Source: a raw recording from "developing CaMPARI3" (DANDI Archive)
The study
CaMPARI is a fluorescent calcium sensor that violet light converts permanently from green to red while calcium is high. It also dims reversibly on binding calcium, the opposite sign to GCaMP. To develop CaMPARI3, the authors expressed CaMPARI1 and candidate variants in mice with viral vectors and compared them by two-photon imaging of the living visual cortex.

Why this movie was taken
It is one of many recordings made to compare variants. Living mouse phpV14-2 expressed CaMPARI1 variant 14 after retro-orbital injection of a PHP.N-capsid virus. Imaging was at 950 nm, 140 µm deep by the recording's name, during visual stimulation of unrecorded type and timing. Left: fluorescence (active neurons should darken). Right: same area, fall below each pixel's 85th percentile in this clip, in noise units, 1 (black) to 10 (white); a calcium rise should appear white. The clip runs 0 to 59.6 s, 150 frames about 0.4 s apart, each averaging 12 raw frames, smoothed in time and space. It is a 172x172 px crop of a 512x512 field, enlarged 2-fold; scale unknown. Crop and excerpt were placed using the authors' traces, so are not a random sample. Motion and bleaching are uncorrected; faint flickering mottle is noise, and movement, stray light or vessel shadows can also show.

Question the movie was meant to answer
Does the sensor's fluorescence change during the recording, and if so where, when and for how long?

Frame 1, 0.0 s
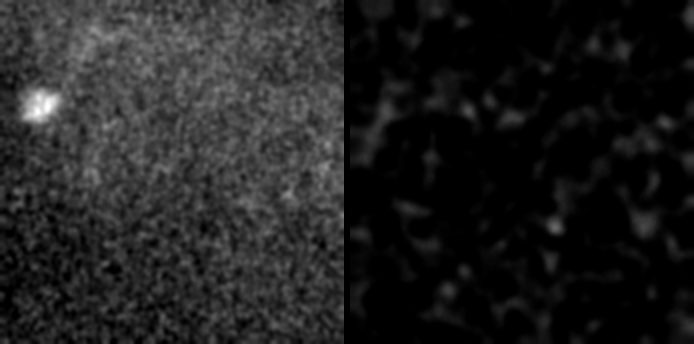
The system is a patch of visual cortex in a living mouse, about 140 µm down, probably upper layer 2/3, where cell bodies sit in a felt of dendrites and axons (neuropil). The virus delivered CaMPARI1 variant 14, a photoconvertible fluorescent protein coupled to calmodulin and a calmodulin-binding peptide. When a neuron fires, voltage-gated channels admit calcium; calcium-loaded calmodulin grips the peptide and dims the protein until pumps and exchangers clear the calcium. Violet light during that state would also convert it permanently to red, but no violet exposure is described here, so the readout is the reversible dimming. The experiment asks whether visual drive produces dips large enough to see.

At the start, no cell shows a convincing calcium rise: the drop map holds only faint, scattered mottle at noise level. One compact structure far outshines the diffuse haze around it. It is probably a strongly expressing soma with low calcium, though autofluorescent material could look similar. The haze is probably sensor in neuropil plus out-of-focus fluorescence. It weakens toward the lower part of the field, through sparser expression, a vessel shadow or uneven illumination; one frame cannot tell. Few other somata stand out, so a response may have to come from the bright cell or from pooled neuropil.

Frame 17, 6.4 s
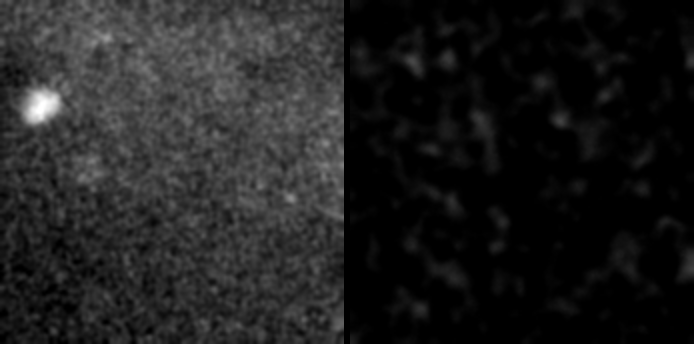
The cortex gives no clear calcium response over these six seconds, though it is not completely steady. The bright cell, if it is a soma, starts about 9% below its usual brightness and climbs to it within about 3 s, while a faint patch over it in the drop map, no stronger than others in the field, fades. That could be the tail of activity before the clip, slight movement or an end effect of smoothing. From then on its sensor probably stays mostly calcium-free. Sparse firing could still escape detection, because a few spikes admit little calcium and this variant may dim only weakly.

The map is emptiest from about 1 to 5 s, so most of the tissue then sits near the bright end of its range for the clip. That could mean low calcium, or simply that bleaching has yet to dim the sensor. The upper neuropil then dims slightly by 6.4 s while the lower half does not; a change this weak cannot be assigned to activity.

A fainter rounded patch beside the bright cell recurs in place, probably a weakly expressing or out-of-focus soma. It shows no sustained dip.

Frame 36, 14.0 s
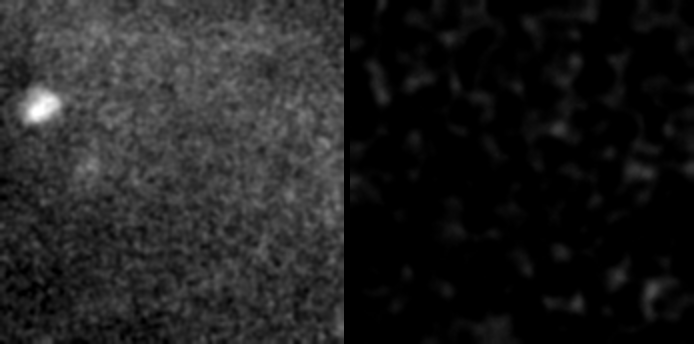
The neuropil goes through a brief shared dimming at 9.2 to 10.0 s, but no single cell shows a resolvable calcium response through 14 s. Faint patches in the drop map join into a mesh over both halves of the field, strongest at 9.6 s, and clear by about 11 s. Weak calcium entry into many dendrites and axons could do this, and so could slight brain movement or a change in how much light reaches the tissue.

The bright cell, once the haze around it is allowed for, does not take part. It is at its usual brightness at 9.6 s and slips by only about 5% near 13.6 s, so if it is a living neuron, its sensor remains mostly calcium-free or its firing is too sparse to dim this variant measurably. The fainter patch beside it also stays in place, without a lasting dip.

A tiny bright spot across the field recurs at the same position, so it is probably a real structure, such as a dendrite or axon swelling cut in cross-section, or an autofluorescent granule. It looks weaker at 14 s, but it had already varied between frames, so this is not evidence of calcium entry.

The shared dip reverses, which argues against strong bleaching so far. Because stimulus timing is unknown, the quiet cell could mean no stimulus, no response or a response too small to see.

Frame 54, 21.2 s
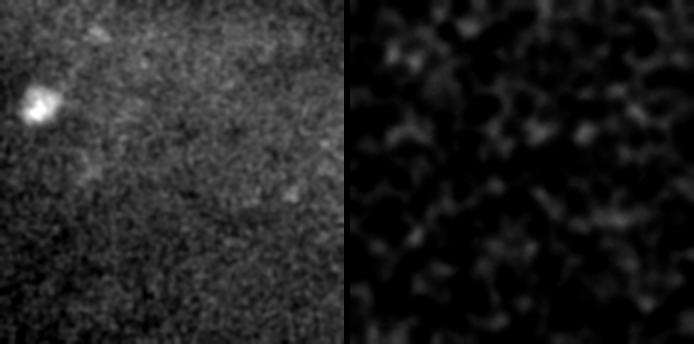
The neuropil may be starting to dim together at 21.2 s, but one moment is not enough to call it a calcium response. Faint patches in the drop map are more numerous and slightly stronger across the whole field than at any earlier time shown. The map had also filled weakly at 17.6 and 18.8 s, then nearly emptied by 20.0 s, so the change is reversible and not steady bleaching.

A shared synaptic drive could admit calcium into many dendrites and axons at once and produce this diffuse dip. A small axial movement of the brain, from breathing or a body movement, fits at least as well: at 21.2 s the bright cell's outline looks rounder, and a small structure above and beside it, faint or absent at 20.0 s, becomes distinct, as if the focal plane had shifted.

The bright cell itself shows no dip, so there is still no evidence that it fired. Whether the neuropil dimming persists will help separate these readings.

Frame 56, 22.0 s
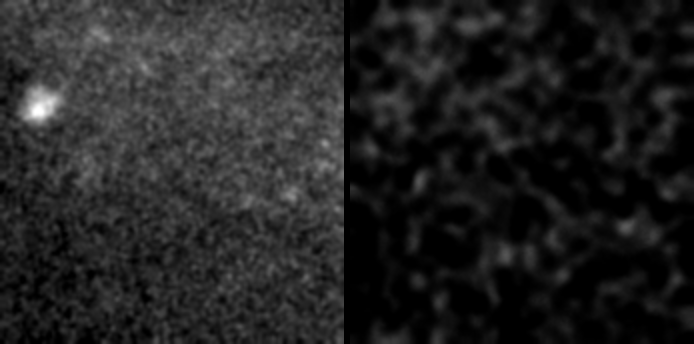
The shared dimming peaks at about 21.6 s and is still strong at 22.0 s, favouring the upper half of the field, where the brighter neuropil lies. Faint patches in the drop map there merge into a loose mesh, while the lower half stays sparser. This keeps a weak shared calcium rise in dendrites and axons possible, but a fall that is larger where the tissue is brighter is also what a common loss of light would give, from movement or from absorption by blood.

The bright cell dims too, by about 10% after allowing for the haze around it, and a faint patch in the map overlies it. The patch is no stronger than patches over the surrounding neuropil, so it does not show that this cell fired. The small structure above it and the weak patch below it fade as well. Such joint fading fits a slight focal shift or another common factor at least as well as synaptic drive; a calcium response in the soma should stand out from its surroundings as it deepens, then recover.

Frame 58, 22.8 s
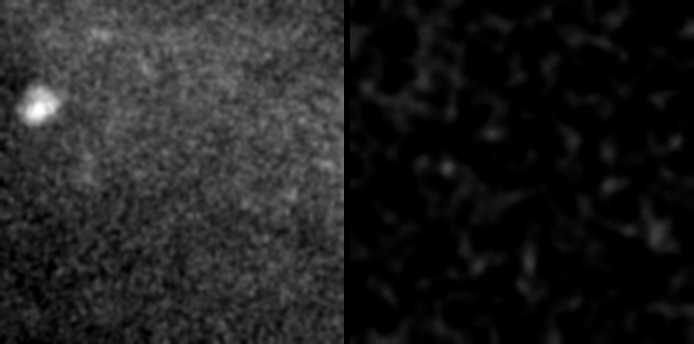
The shared dimming of the neuropil reverses within 0.8 s. The loose mesh over the upper field breaks up by 22.4 s and is mostly gone by 22.8 s, leaving scattered patches no stronger than earlier noise. The main dip therefore lasted about 1 to 2 s, its edges blurred by temporal smoothing. Such quick recovery rules out bleaching but does not identify the cause: pumps and exchangers clearing a small calcium load from dendrites and axons could produce it, and so could the brain settling back into the focal plane.

The bright cell lags behind. Its core looks brighter again, but only because the haze over it has returned; relative to its surroundings it is still about 8% dimmer at 22.8 s. A soma clearing calcium more slowly than the neuropil would do this, though the difference is small and the tiny spot across the field fades meanwhile, which leans toward a focal shift. A small patch low in the map outlasts the mesh, but with no matching soma it is not convincing activity. No individual cell has yet shown a clear calcium response.

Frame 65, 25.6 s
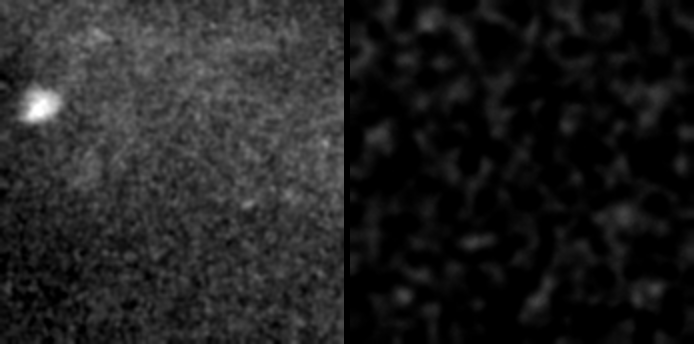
The neuropil begins another shallow, shared dimming, while the bright cell moves the opposite way. The drop map is sparsest at 23.2 s, then fills gradually to a faint mesh over most of the field by 25.2 to 25.6 s. This time the mesh reaches the dim lower half as well as the brighter upper half. Weak calcium entry into many dendrites and axons could do this, but no patch stands clearly above the rest.

The bright cell was still 6 to 10% dimmer than usual at 23.2 to 23.6 s and is back to full brightness by 24.8 to 25.6 s, so it gives no sign of firing now and has outlasted the previous shared dip by about 2 s. A faint patch in the map lies just below it, not over its core. By 25.6 s, small bright points also become distinct elsewhere in the neuropil. These favour slight brain movement, though a small neuropil response could coexist with it. The return of dimming after recovery still argues against bleaching alone.

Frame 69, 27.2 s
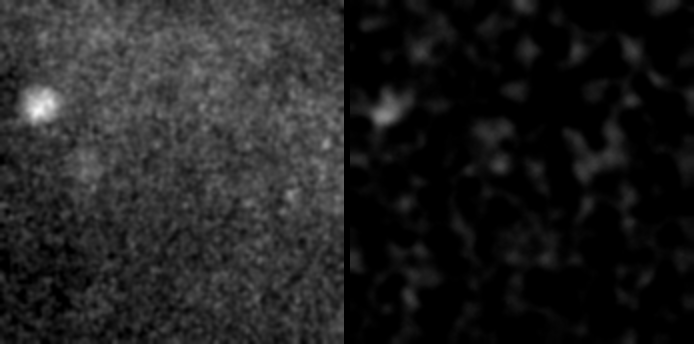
The bright cell begins the first credible calcium response of the recording. The shared neuropil dimming has partly faded by 26.4 s, and no clear patch covers the cell through 26.8 s. Then, within about 0.4 s, the cell loses about 16% of its fluorescence relative to the haze around it, and a patch appears over it in the drop map, stronger than any other in the field. If this is a soma, a short burst of spikes probably opened voltage-gated calcium channels, and calcium-bound calmodulin is now dimming the sensor.

Unlike the earlier dips, this one is centred on the cell while the neuropil holds steady, and the fainter patch beside it does not fade with it. Sideways movement is unlikely, because the cell's total fluorescence falls while its position barely changes. A focal shift remains possible: a bright point that had come into view at 25.6 s fades, the recurring tiny spot near it grows a tail, and the cell's drop is uneven, reaching toward one edge. Bleaching would not start so abruptly in one cell. A deepening and then recovery would strengthen the calcium reading.

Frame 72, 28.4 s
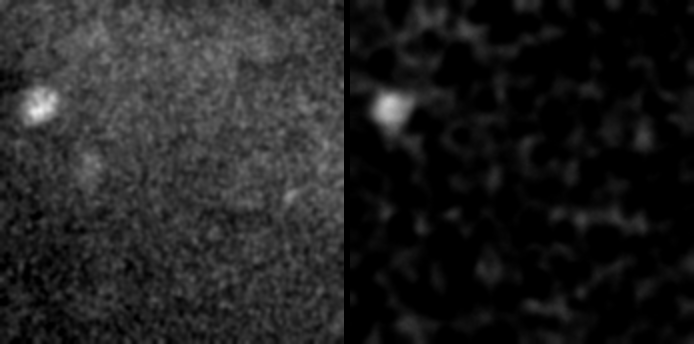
The bright cell's calcium response deepens, which strengthens the case that this is an active neuron. Between 27.2 and 28.4 s its patch in the drop map grows stronger at each step and spreads from one edge into a compact area covering most of the soma, while the cell itself loses brightness and looks patchier. Calcium is probably still entering faster than pumps and exchangers remove it, as in a continuing spike train. Slow sensor binding or temporal smoothing could also stretch a brief burst into this gradual decline.

The fill-in weakens the earlier worry that only an edge had moved. The neighbouring faint patch keeps its brightness and the neuropil map stays near noise, so the response is local. A focal shift is less likely but not excluded: the cell's outline looks slightly smaller and more slanted, and a bright object shows movement most readily. A faint extension below the patch might be a proximal dendrite, but no process is visible there. Recovery has not begun.

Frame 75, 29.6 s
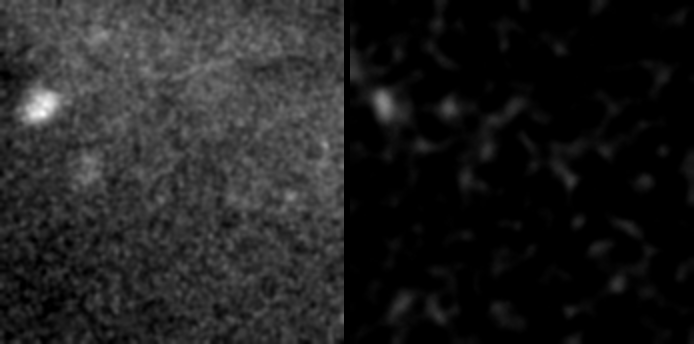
The bright cell passes its peak response and begins to recover. Its dip is deepest at 28.4 to 28.8 s, when the soma has lost about a quarter of its fluorescence, then weakens and shrinks by 29.2 and again by 29.6 s, when the loss is about 15%. If this is calcium, firing has probably slowed or stopped, so pumps and exchangers now outpace entry and sensor molecules lose calcium. Partial reversal within a second argues against bleaching or other permanent loss of sensor.

The time course suits a calcium sensor. Most of the fall came within about 0.8 s, close to the limit set by temporal smoothing, followed by slower deepening; less than half of the loss has been regained in the 0.8 s since the peak. The recovery does not settle the cause, because the strongest remaining dip lies toward one edge of the cell, whereas calcium would more likely clear throughout a soma. The tiny spot across the field, streak-like at 28.4 s, is compact again, and a thin process comes into view in the neuropil. Local activity with a slight focal shift on top is the most plausible reading.

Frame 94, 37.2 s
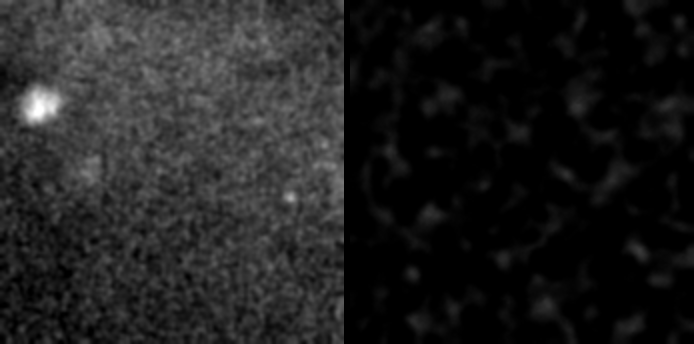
The bright cell recovers in two stages, probably as calcium returns to rest. After the first quick gain it stays 10 to 16% dimmer than its surroundings from 30.0 to 32.4 s, and nears its usual brightness by 33.6 s, so the full episode lasted roughly 6 s. A weak tail suits pumps and exchangers clearing calcium while the sensor unbinds it; the parent sensor CaMPARI1 is known to release calcium slowly (PMC6202339). A second, smaller burst during the tail is also possible.

The neuropil dims across the field in another shallow, shared episode at 30.8 s, but it has recovered by 31.6 to 32.4 s while the cell has not, so most of the tail belongs to the cell.

At 34.4 to 34.8 s the cell dims again by about 10% for roughly a second, most strongly at its upper edge. A brief renewed discharge could do this, but the change is small, uneven and accompanied by slight neuropil dimming, so a small shift in focus fits as well. The cell is back at full brightness by 36 s and dips by only a few per cent at 37.2 s, which argues against lasting bleaching.

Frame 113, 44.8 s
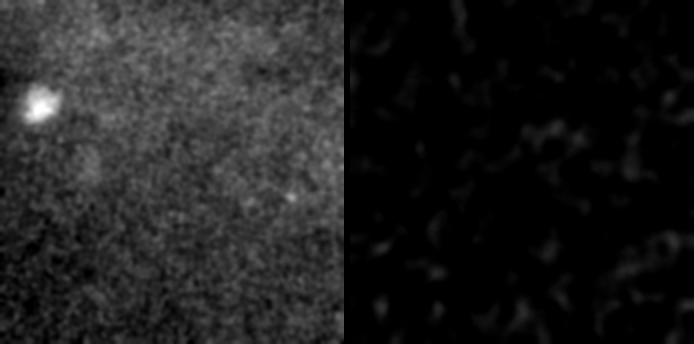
The bright cell stays near rest through most of this interval, with one small, brief dip. At 42.4 to 42.8 s it loses about 10 to 13% of its fluorescence relative to the haze around it, and it is nearly back by 44.0 s. A faint patch covers it in the drop map at 42.8 s and outlasts those over the neuropil by about half a second. A few spikes could do this, but the change is little above the noise and begins during a shared dimming, so it is not convincing.

The neuropil dims together twice, briefly at 37.6 s and again from 40.8 to 42.4 s, when a faint mesh fills most of the field, and the mesh has almost vanished by 43.6 s. Weak synaptic drive or slight brain movement could cause this. That near-empty map this late argues against substantial bleaching.

The tiny spot across the field weakens at 39.6 s, has a thin streak beside it at 40.8 s and is compact again by 43.6 s, much as it changed during the cell's earlier response. This time the cell dims by only a few per cent while the spot is altered, so a similar focal shift need not darken it strongly. That modestly strengthens the calcium reading of the 27 to 33 s episode, though the two shifts may differ in size or direction.

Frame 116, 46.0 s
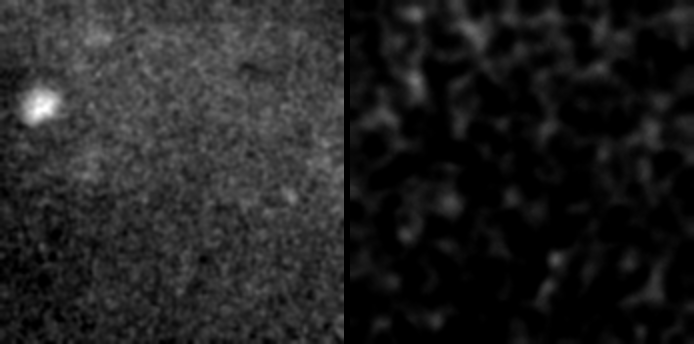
The neuropil enters another shallow, shared dimming, about 2 s after the last one cleared. The drop map is nearly empty at 44.8 s, then fills over the next 1.2 s into a loose mesh, strongest in the upper half. Weak synaptic drive admitting calcium into many dendrites and axons could do this, but structures change along with it: the tiny spot across the field and the weak patch below the bright cell become less distinct, while a narrow dark gap, perhaps a small vessel, sharpens in the upper neuropil. Calcium would not reveal a gap, so a slight focal shift probably contributes.

The bright cell begins to slip as well, to 6 to 10% below its usual brightness relative to the haze around it. That is no more than the shared dimming may account for, so it is not yet a response of its own. One map patch touches its lower edge, and the strongest nearby patch lies in adjacent neuropil, unlike the compact dip over the soma at 28.4 s. The dimming has not yet reversed.

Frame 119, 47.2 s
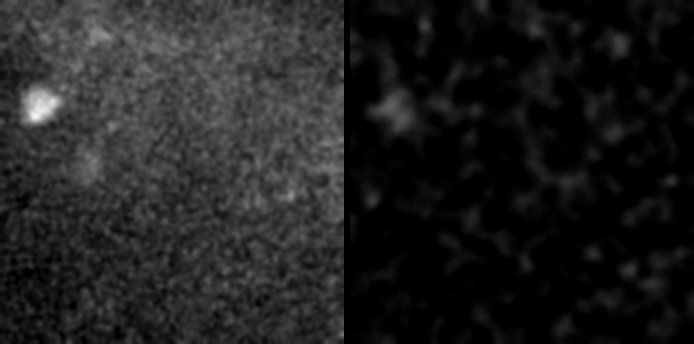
The bright cell shows a second candidate calcium response as the shared neuropil dimming clears. The neuropil mesh thins from 46.4 s and is sparse by 47.2 s, so that dip again lasted only about 2 s. Over the same interval the cell keeps dimming, to about 16% below its usual brightness relative to the haze around it, and a patch in the drop map gathers over it, compact at 46.8 s and the clearest in the field at 47.2 s. If this soma is spiking, calcium entry is again dimming its sensor while its surroundings recover.

The evidence is weaker than at 28.4 s. The loss is smaller, covers about two-thirds of the soma, and grew out of a shared dimming. Sideways movement does not explain it, because the cell's total fluorescence falls while its position barely changes. A focal shift could: the cell's outline becomes more angular, the weak patch below it becomes more distinct, and the narrow dark gap in the upper neuropil becomes less distinct. The cell and its surroundings changing in opposite directions nevertheless favours something local to the soma.

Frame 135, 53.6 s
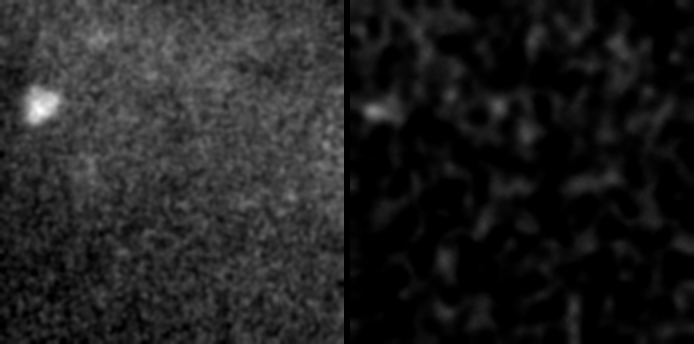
The bright cell recovers from its 47 s dip and then dims again. The loss of about 16% at 47.2 s eases to about 10% by 48.4 s and ends by 49.6 to 50.0 s, roughly 4 s after it began and later than the neuropil, which had mostly recovered by 48.0 s. That order suits a soma clearing calcium, though the episode is small. The return to full brightness again argues against substantial bleaching.

A new fall follows within a second. At 50.8 s the neuropil dims together and the cell loses about 10%; the neuropil then brightens by 52.4 s, but the cell stays roughly 10% below its usual level. Sustained low-rate firing could hold the sensor partly dim in this way, and a small lasting change of focus could also.

At 53.6 s the neuropil enters another shallow shared dimming, strongest in the upper half. The cell has now lost about 13%, and its strongest dip lies at one edge, the one away from the tiny spot across the field, whereas the faint patch at 51.6 to 52.4 s lay on the opposite side. Calcium would probably not switch sides within one soma, so a slight focal change probably shapes this pattern, and the cell's outline has become more triangular.

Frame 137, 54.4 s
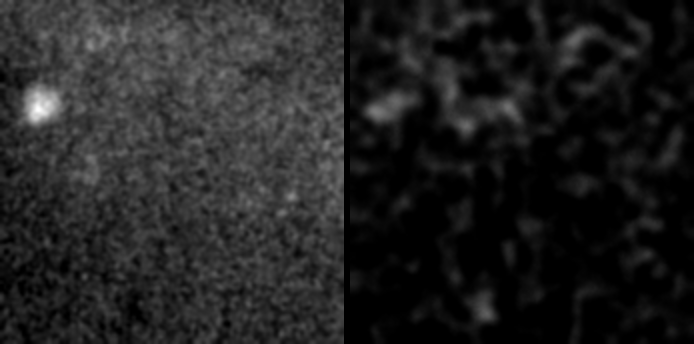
The bright cell's dip spreads from one edge across much of the soma, which supports the idea of a further calcium response. The patch in the drop map is still compact at that edge at 54.0 s, then by 54.4 s it stretches over the core and slightly past the opposite side. Relative to the haze around it the cell has now lost about 15%, its core included. If the cell is spiking, calcium may now be dimming sensor throughout the cell body.

The case stays weak, because the dip has deepened only slightly since 53.6 s while broadening. The cell's outline also turns from triangular to rounder, although its position barely changes and the tiny spot across the field stays in view, so any shift is probably small and along the line of sight.

The upper neuropil dims further, its mesh gathering into coarser patches beside the cell that nearly match the cell's own dip. Shared synaptic drive, movement or loss of light could therefore account for part of both, unlike the isolated dip at 28.4 s.

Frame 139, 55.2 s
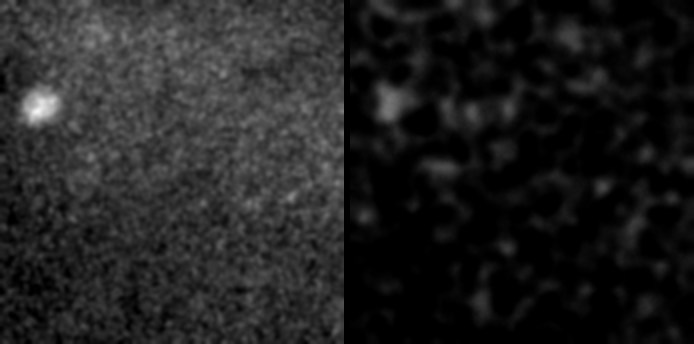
The bright cell's dip deepens and settles over its core as the coarse neuropil dimming eases, which strengthens the case for a further calcium response. By 54.8 s the patch in the drop map has left the far edge where it began, and by 55.2 s it is compact, centred on the soma and the clearest in the field. The cell has now lost about 19% of its fluorescence relative to the haze around it. The coarse neuropil patches beside it weaken meanwhile, so shared drive no longer explains its dip so well. Continuing spikes, or calcium still waiting to be pumped out, could keep the sensor dim in the cell body.

The weak patch below the cell also fades, the tiny spot across the field becomes less compact, and the soma's outline turns from round to broad and slanted. Sideways movement would not remove light from the whole cell, but a slight focal shift could cause such joint changes. The evidence remains weaker than at 28.4 s, and recovery has not begun.

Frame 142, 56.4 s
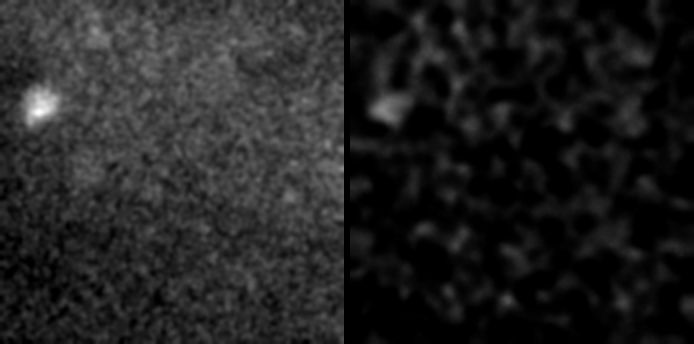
The bright cell passes the deepest point of this episode. It reaches about 20% below its usual brightness at 55.6 s, then regains a little, to about 17% below at 56.4 s, while its patch in the drop map changes from a narrow column to a wedge across the lower soma and remains the clearest in the field. If the cell is spiking, calcium removal by pumps and exchangers now slightly outpaces entry.

The shape argues for caution, because the strongest dip keeps moving within the soma and the outline turns from broad to triangular. The weak patch below the cell, which had faded at 55.2 s, is distinct again by 56.0 s. The cell's position barely changes, so a slight focal shift, perhaps combined with activity, is the main alternative.

The neuropil dims together again from 56.0 s, reaching the lower half too. Part of the cell's present loss may be shared with it, so this dip is less isolated than the one at 28.4 s.

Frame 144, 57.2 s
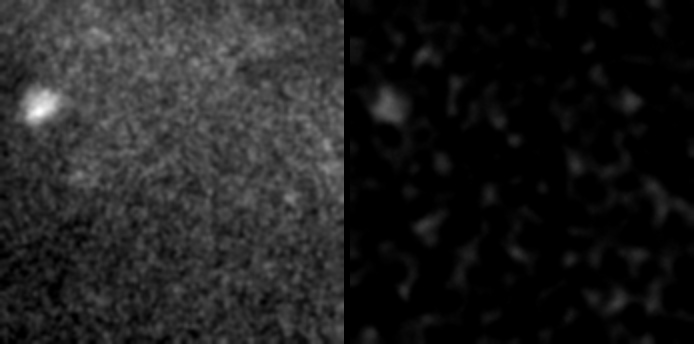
The bright cell's sensor stays dimmed after its surroundings recover. The shared neuropil dimming that started at 56.0 s thins by 56.8 s and is nearly gone from the upper field by 57.2 s, so that dip lasted only about 1 s. The cell has hardly followed: it is still about 15% below its usual brightness relative to the haze around it, against about 20% at its deepest. Its patch in the drop map weakens, largely because the overlying haze has returned, yet it remains among the clearest in the field. If the cell was spiking, firing has probably slowed, and pumps and exchangers are clearing the remaining calcium.

A dip that outlasts the neuropil's recovery favours a signal local to the soma. It still changes shape, from a wedge to a squarer area reaching toward the upper edge. Sideways movement is not the cause, because the whole cell has lost light and its position barely changes. The weak patch below and the tiny spot across the field remain visible, so any focal shift is probably small, but one affecting mainly this cell is not excluded.

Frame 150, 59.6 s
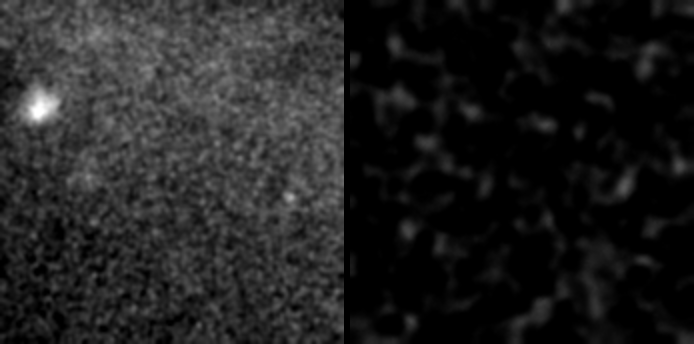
The bright cell recovers only partly before the clip ends. Its loss shrinks from about 15% at 57.2 s to about 10% at 58.0 to 58.4 s, as expected if pumps and exchangers lower calcium and the sensor releases it, and then stays near 10 to 14%. The patch in the drop map has faded to a trace by 58.0 s, but the neuropil is near its brightest then, and the returning haze over the cell hides what remains. This near-empty map so late argues against substantial bleaching of the tissue.

From 58.8 s the neuropil seems to dim again, and a patch at the cell's upper edge is little stronger than those around it, so there is no clear new response. The tiny spot across the field sharpens meanwhile, which suggests slight focal movement; smoothing with fewer frames at the clip's end may also raise noise.

Overall, the sensor's fluorescence changes reversibly. The cell's 27 to 33 s dip is the best candidate for spiking, those near 47 and 56 s are weaker candidates, and the brief shared dips cannot be assigned to calcium without motion correction and stimulus timing.

